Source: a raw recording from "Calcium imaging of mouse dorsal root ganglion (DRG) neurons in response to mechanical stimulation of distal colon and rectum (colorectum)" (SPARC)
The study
The authors record mouse dorsal root ganglia (DRG) ex vivo, still connected to the distal colon and rectum, to study how colorectal afferents respond to mechanical and chemical stimuli and in which ganglia the responding neurons lie.

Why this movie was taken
It is one of many recordings, collected to survey ganglia at several spinal levels; nobody chose it for what it shows. It shows the T13 DRG of mouse 20201006 (saline group; treatment details not given). VGLUT2 sensory neurons express GCaMP6f (brighter when calcium rises); only a small share of a ganglion's neurons serve the colon. The stimulus, read from the file name, is graded colorectal distension (15 to 60 mmHg); onset times are not recorded. Left: widefield fluorescence, reduced in size. Right: the same field, aligned, showing local rise over baseline relative to surroundings (black none, white 5%), lightly smoothed; whole-field changes are hidden, and movement, focus shifts or debris can light it up. Rings or crescents during shifts are probably dust. One frame in 7 of 1225 was kept (175 frames), so brief events may be missed. No time stamps or reliable scale; complete recordings of this series last about 30 to 35 s.

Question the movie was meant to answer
Do any neurons in this ganglion change their calcium signal during colorectal distension, and if so which ones, when and for how long?

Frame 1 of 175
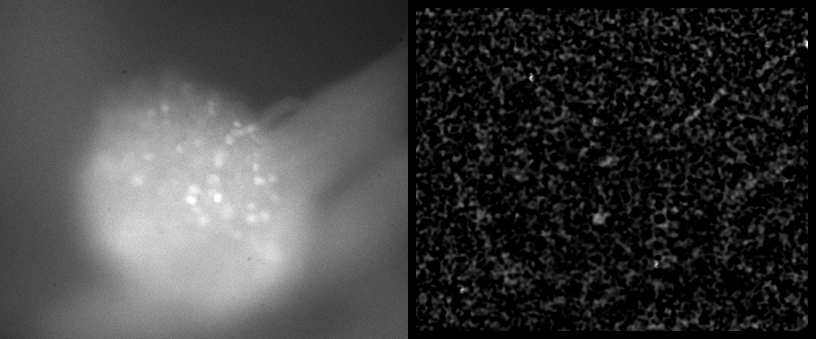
This T13 ganglion houses the cell bodies of sensory neurons whose axons split, one branch running to the periphery and the other to the spinal cord. The few that serve the colon probably reach it through the splanchnic route. When distension stretches the gut wall, mechanosensitive channels depolarize their endings and spikes travel inward. From work on other sensory neurons, spikes that invade the soma open voltage-gated calcium channels, and GCaMP6f brightens as calcium binds, then fades over a second or so as calcium is cleared. The soma thus reports firing that began in the colon, and graded pressure should separate low-threshold from high-threshold afferents.

For now the ganglion looks quiet. Several dozen round somata stand out, mostly in the half nearer the emerging nerve trunk, but steady brightness may reflect strong reporter expression, raised resting calcium, damage or simply good focus, so it does not identify them as colonic. The diffuse glow around them probably comes from deeper, out-of-focus neurons. The local-rise map is mostly noise; one faint, soma-sized patch beside the brightest cluster is too weak to call a response, and the smallest sharp specks are much smaller than somata. No neuron can yet be tied to distension.

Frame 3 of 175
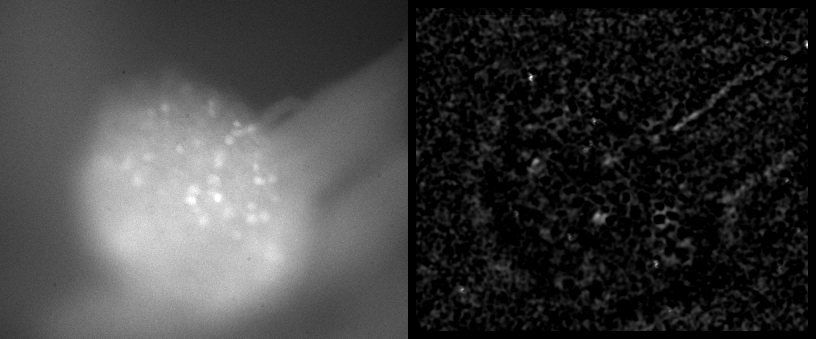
One neuron in the half of the ganglion away from the nerve trunk has probably just fired. Its soma was indistinct in the first two frames and now stands out faintly between its neighbours, with a matching soma-sized local rise in GCaMP6f. If this recording has the usual length, kept frames are about 0.2 s apart, so the onset is fast enough for calcium entering through voltage-gated channels as spikes reach the soma. The adjacent somata do not rise with it, which argues against a focus change. It is still a weak, one-frame signal, and without a stimulus time it could be spontaneous rather than driven by gut stretch.

The patch beside the brightest cluster has persisted with little change, so it is not just noise, but no onset is visible and raised calcium cannot be separated from a small offset in position or focus. The line along the trunk's edge and the mesh around nearby somata follow tissue borders, so slight movement explains them better than conducted activity.

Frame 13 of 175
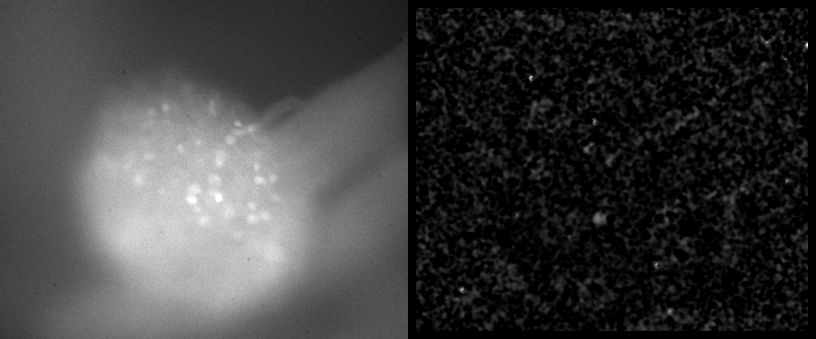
The neuron that brightened away from the trunk has already fallen back: its extra GCaMP6f signal is only a trace by frame 5 and lost in the noise by frame 8, roughly a second after the rise if the recording has the usual length. A single spike or short burst could do this, with calcium entering briefly and then being pumped out or buffered. So quick a loss argues against sustained firing. A weaker rise returns at the same place around frame 12, so this spot may be active repeatedly, or may be moving.

A second, fainter soma-sized patch, near the middle of the ganglion, also loses much of its rise by about frame 9 and only partly regains it at 12. Clearance of calcium raised before the recording began would fit, but no onset was seen.

The ganglion slips abruptly at frames 8 to 10 and then holds: the trunk-edge line and the mesh around somata fade together. A pull through the attached nerve during distension could do this, but one slip cannot show it. The patch beside the brightest cluster holds nearly steady through it, which weakens movement as its cause, though a fixed offset is not excluded.

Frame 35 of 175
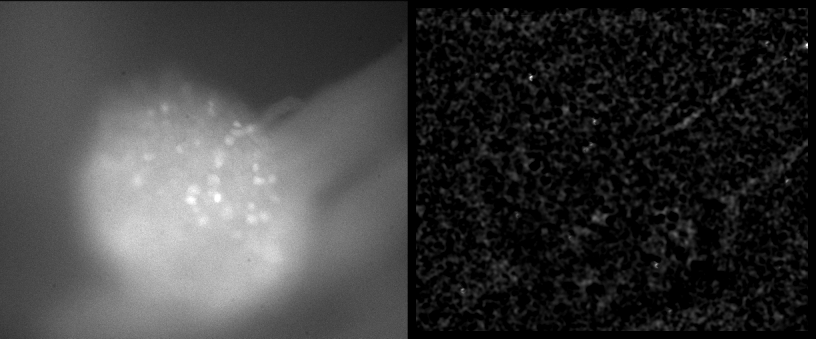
A site in the half away from the trunk is lighting up rhythmically rather than once. The soma-sized spot that rose at frame 3, and weakly at 12, rises again at 20 to 21 and at 29, each time for two or three kept frames, so about every 9 frames (some 1.7 s if the recording has the usual length). A neuron firing at a regular pace could do this, and so could a small rhythmic movement of the tissue beside it. The rhythm was already present in the first frames and does not change when the ganglion shifts, which argues against a response to gut stretch.

The neuron at the ganglion edge facing the trunk may be starting to gain calcium: its fluorescence creeps up from about frame 29, before the tissue moves again, but it is still hard to separate from its surroundings.

The ganglion keeps its shifted position until about frame 31, some 4.6 s in all, then slips back over 32 to 35: lines return along the trunk, and several nearby somata become dark holes with brighter rims. Many neurons losing calcium only in their centres is much less likely than softened focus. The patch beside the brightest cluster dims over the same frames, so its loss cannot be read as recovery.

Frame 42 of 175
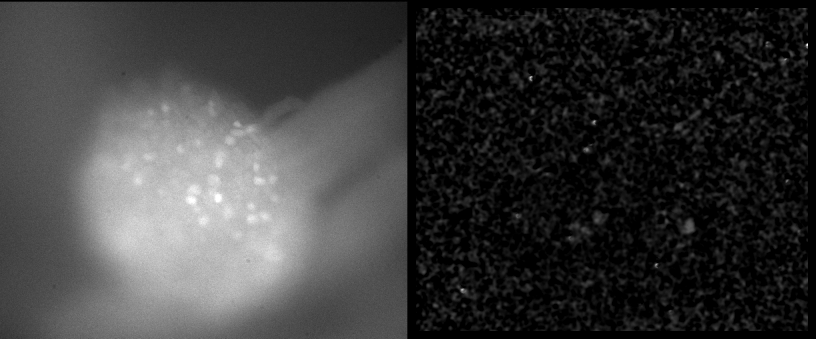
A neuron at the edge of the ganglion facing the nerve trunk is taking up calcium. A soma-sized GCaMP6f rise is already discernible there at frame 36, inside the mesh around nearby somata, and becomes compact by 41 and 42 as the trunk-edge lines and mesh fade. The soma's fluorescence has gained about 1.5% relative to its surroundings since about frame 26. It climbed through both the slip at 32 and the abrupt return to a shifted position at 40 without a jump, which fits slow calcium entry better than movement. It is still weak and needs to last or decay.

In the half away from the trunk, the rhythmic site brightens again at frames 37 and 38, on its schedule of about 9 frames, and is lost by 39 to 40. Since it keeps time whether or not the ganglion moves, refocusing does not explain it. A broader haze beside it at frames 40 and 41 does come with the slip, and I would not count it.

The patch beside the brightest cluster persists, dimmer than at the start. The ganglion has now been pushed to a shifted focus twice, at 9 and 40, but nothing yet ties any neuron to distension.

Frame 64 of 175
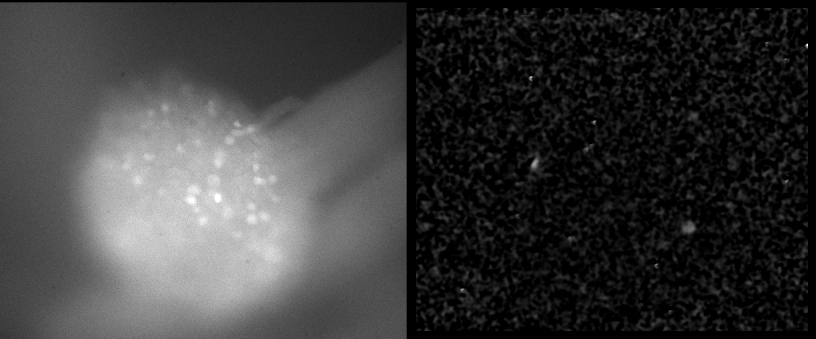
A neuron between the brightest cluster and the ganglion edge fires two brief bursts. Its soma-sized GCaMP6f signal jumps within one or two kept frames at 48 to 49 and again at 57, by about 2%, and is nearly gone three to four frames later, under a second if the recording has the usual length. A fast onset and slower fall at exactly the same place is how calcium entering with one or a few spikes and then being cleared should look, and the ganglion is holding still both times. In this kind of preparation GCaMP6f can resolve single spikes (PMC6513768).

The neuron at the edge keeps its rise through frame 64, more than 5 s after it emerged. Calcium from one burst should clear sooner, so continued firing is possible; slow clearance or a lasting focus offset is not excluded.

The patch beside the brightest cluster has sunk into the noise by about frame 55. Away from the trunk, the slanted site lights up at 46 to 47, at 55 and at 64, keeping its beat of about 9 frames. Its narrow, slanted shape could mean a partly focused neuron firing regularly or a moving structure. Distension remains unproven as the trigger of any of these.

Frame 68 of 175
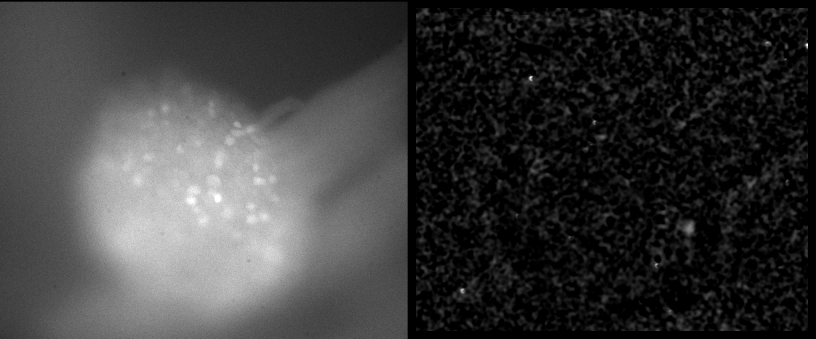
The neuron at the ganglion edge keeps its raised calcium while the tissue around it slips. From frame 65 the ganglion moves back toward its earlier position after about 25 frames in the shifted one (roughly 5 s if the recording has the usual length): the trunk-edge lines return and a neighbouring soma becomes a dark hole with a brighter rim. The edge neuron's GCaMP6f rise does not drop with them, more than 6 s after it emerged, so a passing movement effect cannot explain it. Continued firing or slow clearance remain open.

Away from the trunk, the slanted site fades from frame 65 and is nearly lost by 68. This looks like the end of one more of its regular episodes, slightly prolonged. Its stepwise fade would suit pumping and buffering of calcium after a burst, but the regular beat leaves local movement equally possible.

A small, soma-sized rise appears in the ganglion's middle at 66 and 67 and weakens at 68. It gains only about 1% and coincides with the slip, so I would not count it alone. Without a stimulus time no neuron can be assigned to colonic stretch.

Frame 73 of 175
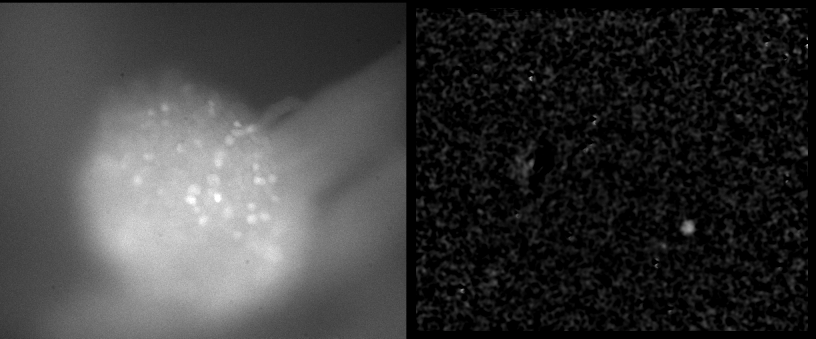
The ganglion is probably being pulled by the third step of distension. At frames 72 to 73 it jumps to a shifted position and focus for the third time, after 9 and 40; the earlier shifts lasted about 24 frames with about 8 frames between them. Distension in this kind of preparation is given as 5 s steps of 15, 30, 45 and 60 mmHg (PMC6513768), and other distension recordings of the series move in the same four-step way while a shear-flow recording does not. At about 0.2 s per kept frame the durations match, so the movement probably marks the pressure steps that the file does not record.

Against that clock, the edge neuron does not simply follow stretch. Its raised calcium, present since about frame 36, showed no dip during the release between 65 and 72, although cleared calcium should have shown within 1.6 s. Its rise strengthens at 73, but better focus arriving at the same moment could sharpen it.

Away from the trunk, the slanted site lights only weakly at 72, near its usual time, and a dark hole opens beside it at 73. That pair suits tissue moving past, and makes a burst of firing less secure.

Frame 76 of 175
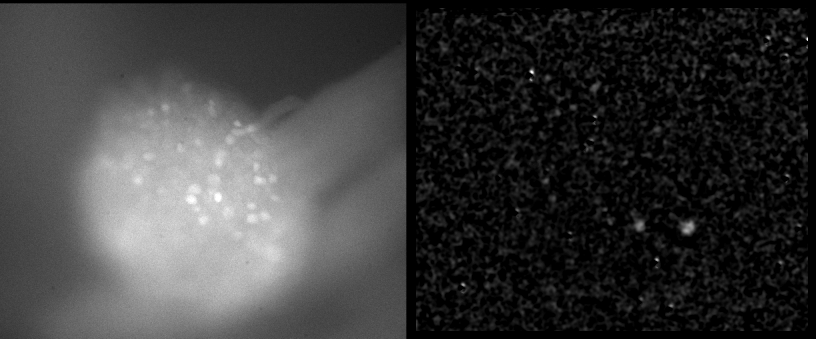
The neuron between the brightest cluster and the ganglion edge, the one that fired briefly around frames 49 and 57, has fired again, more strongly. Its GCaMP6f rise is near noise at 74, jumps at 75 and strengthens at 76, with a gain of at least 2% in the fluorescence itself. Onset within one kept frame and a further climb suit several spikes adding calcium faster than it is cleared. It has no dark partner, and the main shift of the ganglion was already complete, so movement is a weak explanation.

The burst starts about 0.4 s after the probable third distension step at 73, which is soon enough for a stretch response. However, the same neuron was silent at the start of the first two steps, and its earlier bursts came about 1.7 and 3.4 s into the second, so the timing may be chance.

The edge neuron keeps its raised calcium. Away from the trunk, the lit patch and its dark neighbour persist at 74 and vanish together at 75, as expected of tissue moving rather than of calcium.

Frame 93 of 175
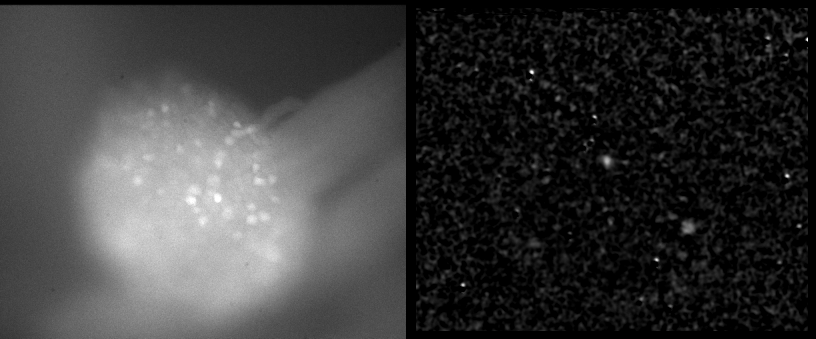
A third neuron, near the middle of the ganglion and a few cell widths from the brightest cluster, is steadily gaining calcium. Its soma-sized GCaMP6f rise climbs from about frame 80, peaks near 91 at about 3% above its surroundings and stays high through 93. The ganglion holds its shifted position throughout, so this slow ramp fits repeated spikes adding calcium faster than it is cleared better than movement. It develops within the probable third distension step, but over about 2 s rather than at its onset.

The second neuron peaks at frame 78, about 5% above its surroundings, then loses half of that in roughly 0.3 s and reaches noise by about 82, as calcium should after a short burst. The edge neuron peaks near 79 and weakens from about 87, although the step is still held. It may be adapting or firing less for reasons of its own; a neuron reporting pressure faithfully would hold.

The slanted site lights at 80 to 82 and 89 to 91, keeping its beat of about 9 frames with a weaker flicker between. Staggered activity within one steady step could reflect different afferents, but spontaneous firing is equally open.

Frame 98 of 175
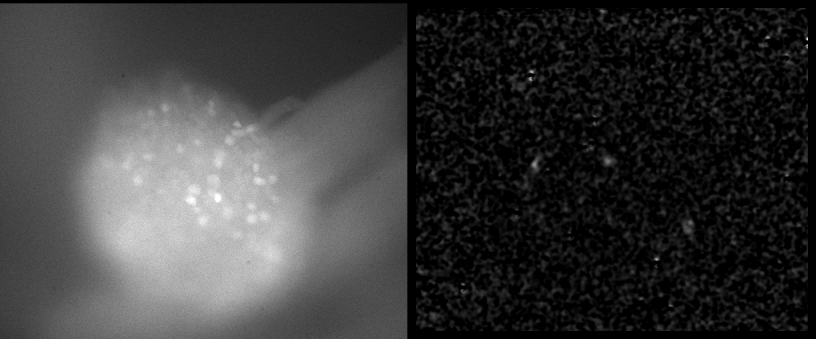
The third neuron, near the middle of the ganglion, loses signal just as the probable third distension step ends. Its GCaMP6f rise holds at much the same strength through frame 96, then weakens at 97 and again at 98. The ganglion begins to slip back at 97 too, after about 24 frames in the shifted position: focus softens and the fixed specks change. A stretch-driven neuron would fall silent at this moment, and calcium clearance could dim it this fast, but defocus alone would do so as well, so this fall cannot separate them.

The edge neuron dims over the same last frames. Its decline began at about 87, while the ganglion was still steady, so that earlier part is probably a real fall in calcium, and only the last part may be apparent.

Away from the trunk, the slanted site flickers at 94 and returns clearly at 98, on its beat of about 9 frames and not because of the slip. A rhythm that runs through held steps and releases alike is unlikely to be a response to distension; regular firing or a small pulsing movement beside the soma remains possible.

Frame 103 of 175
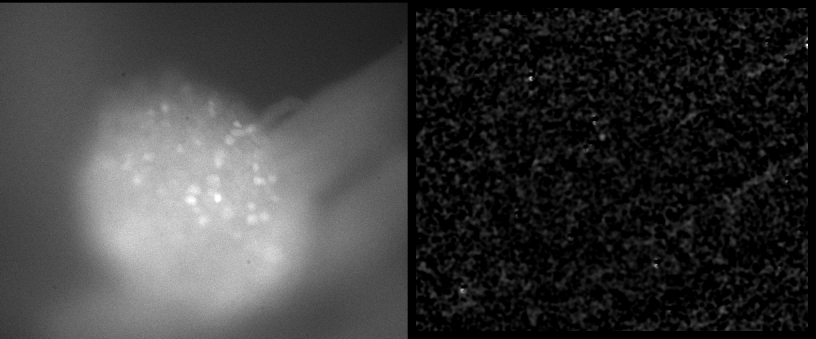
The third neuron, near the middle of the ganglion, has lost most of its extra signal. Its GCaMP6f rise fades in place through frames 99 and 100 and nears noise by about 102, roughly a second after it began to weaken. Pumping and buffering after firing stopped would fit. However, the ganglion has been slipping back over the same frames, before the trunk-edge lines show at 101, so defocus may account for part of the loss.

The edge neuron also sinks to noise by frame 103, about 13 s after it emerged, despite a brief flicker at 101. It showed no loss in the earlier release at 65 to 72, and it had been falling since 87, so real clearance is the better reading here. Its long rise ran across two releases and most of two steps, unlike a neuron that follows pressure.

A compact, soma-sized spot in the ganglion's middle emerges at 100 and 101, is clearest at 102 and weakens at 103. It lies about two cell diameters from the third neuron, at the site that rose faintly at 66 and 67, so it is probably a separate neuron. Both rises came between steps, with the tissue moving, so it is not yet secure. The slanted site returns at 102 as usual.

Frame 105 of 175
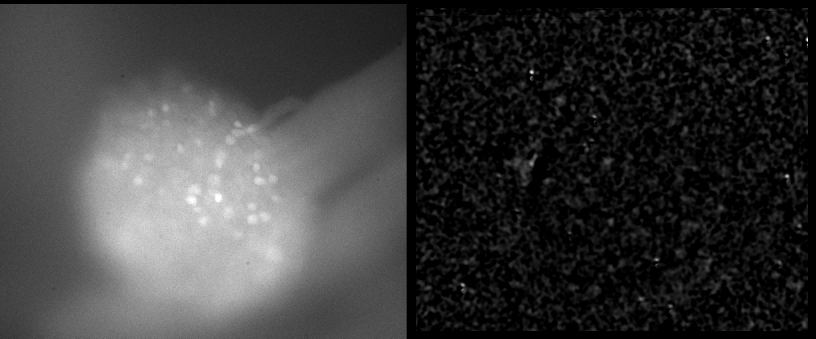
The ganglion is probably being displaced again, by the fourth distension step. Neighbouring somata blur at frame 104 and sharpen at 105, and the fixed specks change, about 8 frames after the previous release.

The third neuron, near the middle, regains a faint soma-sized rise at 104 and 105, at most half of its earlier strength. Better focus would restore some of its signal, and new firing could add to it; the two cannot be told apart while the tissue moves. The edge neuron and the second neuron stay close to noise, which supports real clearance in the edge neuron rather than a signal hidden by movement.

Away from the trunk, the slanted site shows at frame 105 as a bright patch pressed against a long dark band. Tissue slipping past explains this pair best; calcium entry into one soma would not darken a strip longer than a cell beside it.

The compact spot in the ganglion's middle weakens at 104 and is gone by 105, about 1 s after it emerged. That would suit a brief burst and clearance, but it fell as the shift began, so I would not count it alone.

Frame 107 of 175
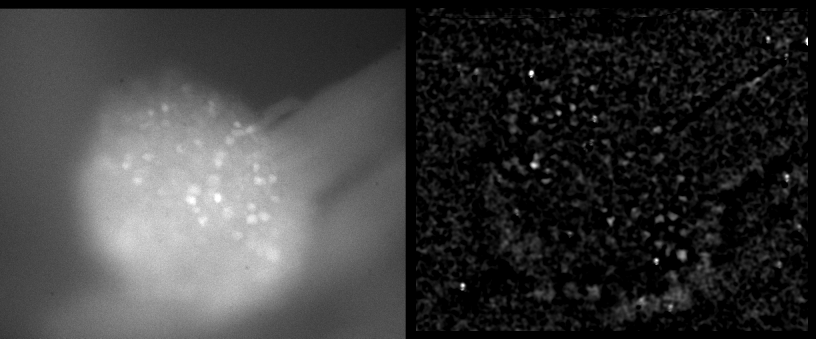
Most of the ganglion's neurons are being moved into sharper focus rather than firing together. More than a dozen soma-sized GCaMP6f rises appear at once at frame 106, in both halves of the ganglion, and hold at 107. They arrive with the trunk-edge line and a broad haze along the ganglion's margin, neither of which calcium entering individual somata would produce. This is the fourth and largest of the abrupt shifts, after 9, 40 and 73. Shifts that grow from step to step fit distension at rising pressure tugging on the attached nerve. Few T13 neurons serve the colon, so even the strongest step should not recruit so many at once, although a few real responses could be hidden among them.

The slanted site away from the trunk loses its long dark band at 106, then becomes rounder and much brighter at 107, where a raw soma also stands out more clearly. That brightening falls on its usual beat of about 9 frames; the extra strength comes with the sharper focus, so neither needs a response to pressure.

The third neuron keeps only a faint rise and does not strengthen, so the probable top pressure step does not drive it as the third step seemed to.

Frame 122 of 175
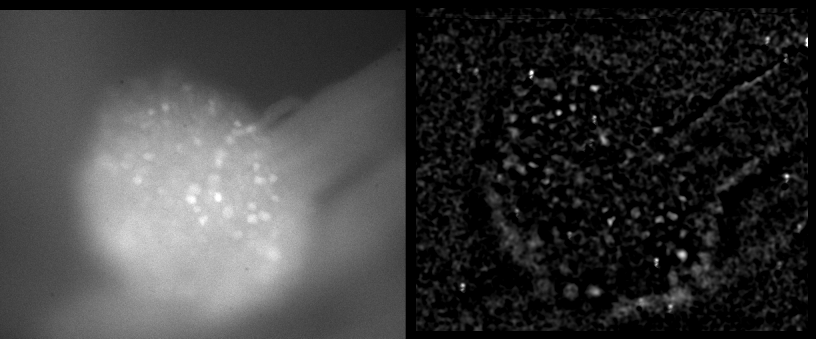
Two neurons probably fire while the ganglion is held displaced by the fourth distension step. The second neuron, between the brightest cluster and the edge, jumps at frames 114 to 115 by about 4% and falls back by about 118, the same fast rise and slower loss as its bursts at 49, 57 and 75 to 79. It comes about 2 s into the step, not at its onset.

The neuron in the ganglion's middle, whose rises at 66 to 67 and 101 to 103 looked uncertain, is near noise at 115, faint at 117, clear at 119 to 120, about 3% up, and only slightly weaker at 122. Calcium building over several spikes would fit, and the tissue holds nearly still, so movement is now a weaker explanation for this site.

Most other somata keep the rises that appeared at frame 106, together with the trunk-edge lines and margin haze, so displacement still explains them better than shared firing. The third neuron fades to noise by about 117 and the edge neuron stays quiet, although the step is held. The slanted site keeps flickering, at 111, 115 to 116 and 120. Activity at such scattered times gives no clear link to the pressure step.

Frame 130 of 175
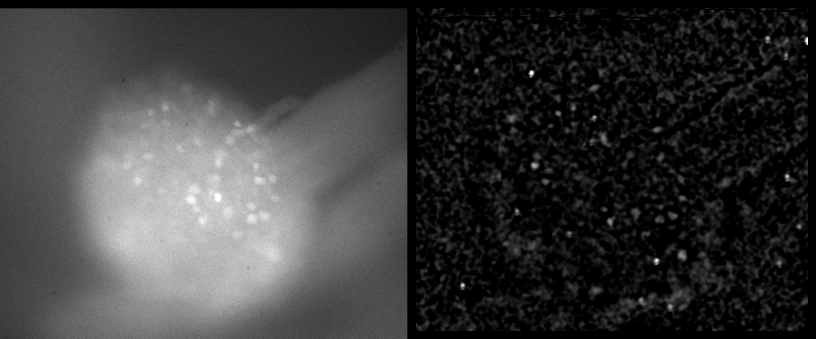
Most of the ganglion's neurons are slipping out of the displaced focus as the fourth distension step probably ends, not ending a shared burst of firing. The many soma-sized GCaMP6f rises hold through frame 128, weaken at 129 and are much reduced at 130, as are the trunk-edge lines and margin haze. Calcium clearance could dim somata over about half a second, but would not also remove tissue borders. The shift lasted about 24 frames, close to 5 s, like the three before it. The brightest soma near the margin haze keeps a trace at 130, probably because it started higher.

The middle neuron behaves differently. Its rise from about 119 declines through 123 to 128 while its neighbours hold, which favours real calcium clearance after a burst. It rises again a little at 130, but the slip makes that part uncertain.

The slanted site brightens at 123 to 125, dims at 126 and 127, and is bright again at 129 and 130. These are its usual beats with weaker ones between, raised by the sharper focus, and they start before the release. No neuron starts firing in step with the pressure change.

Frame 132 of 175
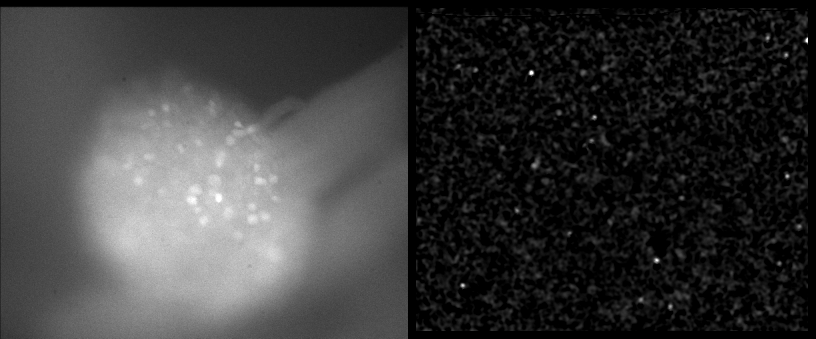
Most of the ganglion's neurons have returned to nearly their earlier focus as the fourth distension step is released. The many soma-sized GCaMP6f rises shrink further at frame 131 and are almost lost by 132, together with the trunk-edge lines and the margin haze. The soma near that haze loses its trace as well, and a nearby soma-sized area now lies below its surroundings. Neurons that stop firing could dim this fast, but the simultaneous loss of tissue borders makes displacement the better account of the whole episode since 106. The ganglion recovers only about half of its sideways shift, so the strongest pull leaves it resting in a new place.

The middle neuron's small rise at 130 fades to a faint arc by 132, which clearance or the moving tissue could produce.

The slanted site away from the trunk stays lit at 131 and 132, changing from a compact spot back to a narrow slant. The changing outline suits a soma settling into place. No new neuron brightens, and no neuron has answered the release.

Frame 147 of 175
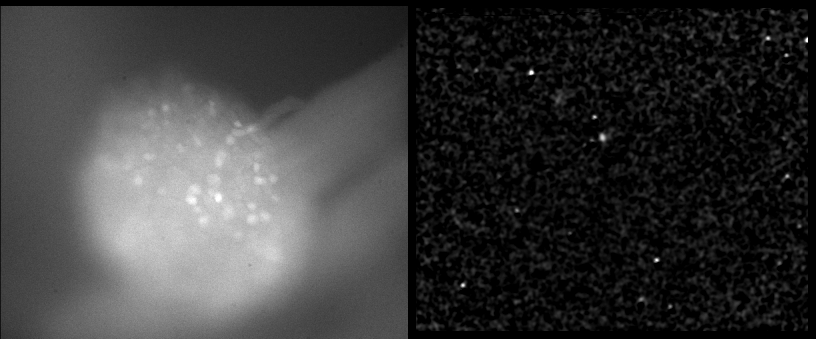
The neuron in the ganglion's middle, between the nerve trunk and the slanted site, has probably started firing again and is still building up calcium. Its GCaMP6f rise is no more than haze at frame 139, becomes compact at 142, rounder and stronger at 145, and brightest at 147, about 3% above its surroundings after a climb of 1.6 s. Such a climb suits repeated spikes letting in calcium faster than pumps and buffers remove it. It is the site that rose around 119. The trunk-edge lines stay absent, the fixed specks hold their places and no dark partner opens, so movement is a weak explanation.

The last probable distension step ended at about 130, so this climb begins nearly 2 s after release, in a resting gut. Firing unrelated to stretch, or a delayed after-response, therefore fits better than a direct response to pressure.

The slanted site lights at 137 and again at 141 to 142, keeping its usual rhythm without any step. A diffuse patch farther from the trunk at 147 is too weak to count.

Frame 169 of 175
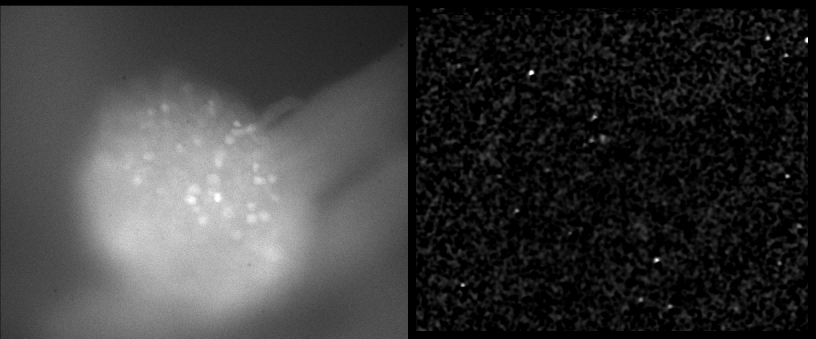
The second neuron, between the brightest cluster and the ganglion edge, fires two more brief bursts, well after the probable last distension step. Its GCaMP6f signal jumps by about 2% at frames 154 to 155 and again at 166, and each time falls away over about four frames. Shape and place match its bursts during the steps, while the ganglion now rests, so this neuron does not need gut stretch to fire. Spontaneous activity is the simplest account, though a lasting after-effect of distension is possible.

The neuron in the ganglion's middle has stopped its burst: its rise is clearly weaker at frame 151 and near noise by 156. It fades in place without trunk-edge lines or a dark partner, so pumping and buffering explain the loss. It brightens briefly around 158, then more strongly at 164 to 165, about 2%, and is dimmer but still raised at 169, so it is probably firing in repeated bursts.

The slanted site lights at 150, 159 and 167 to 168, still about every 9 frames; the patch farther from the trunk at 151 was one of these. No group of neurons responds together.

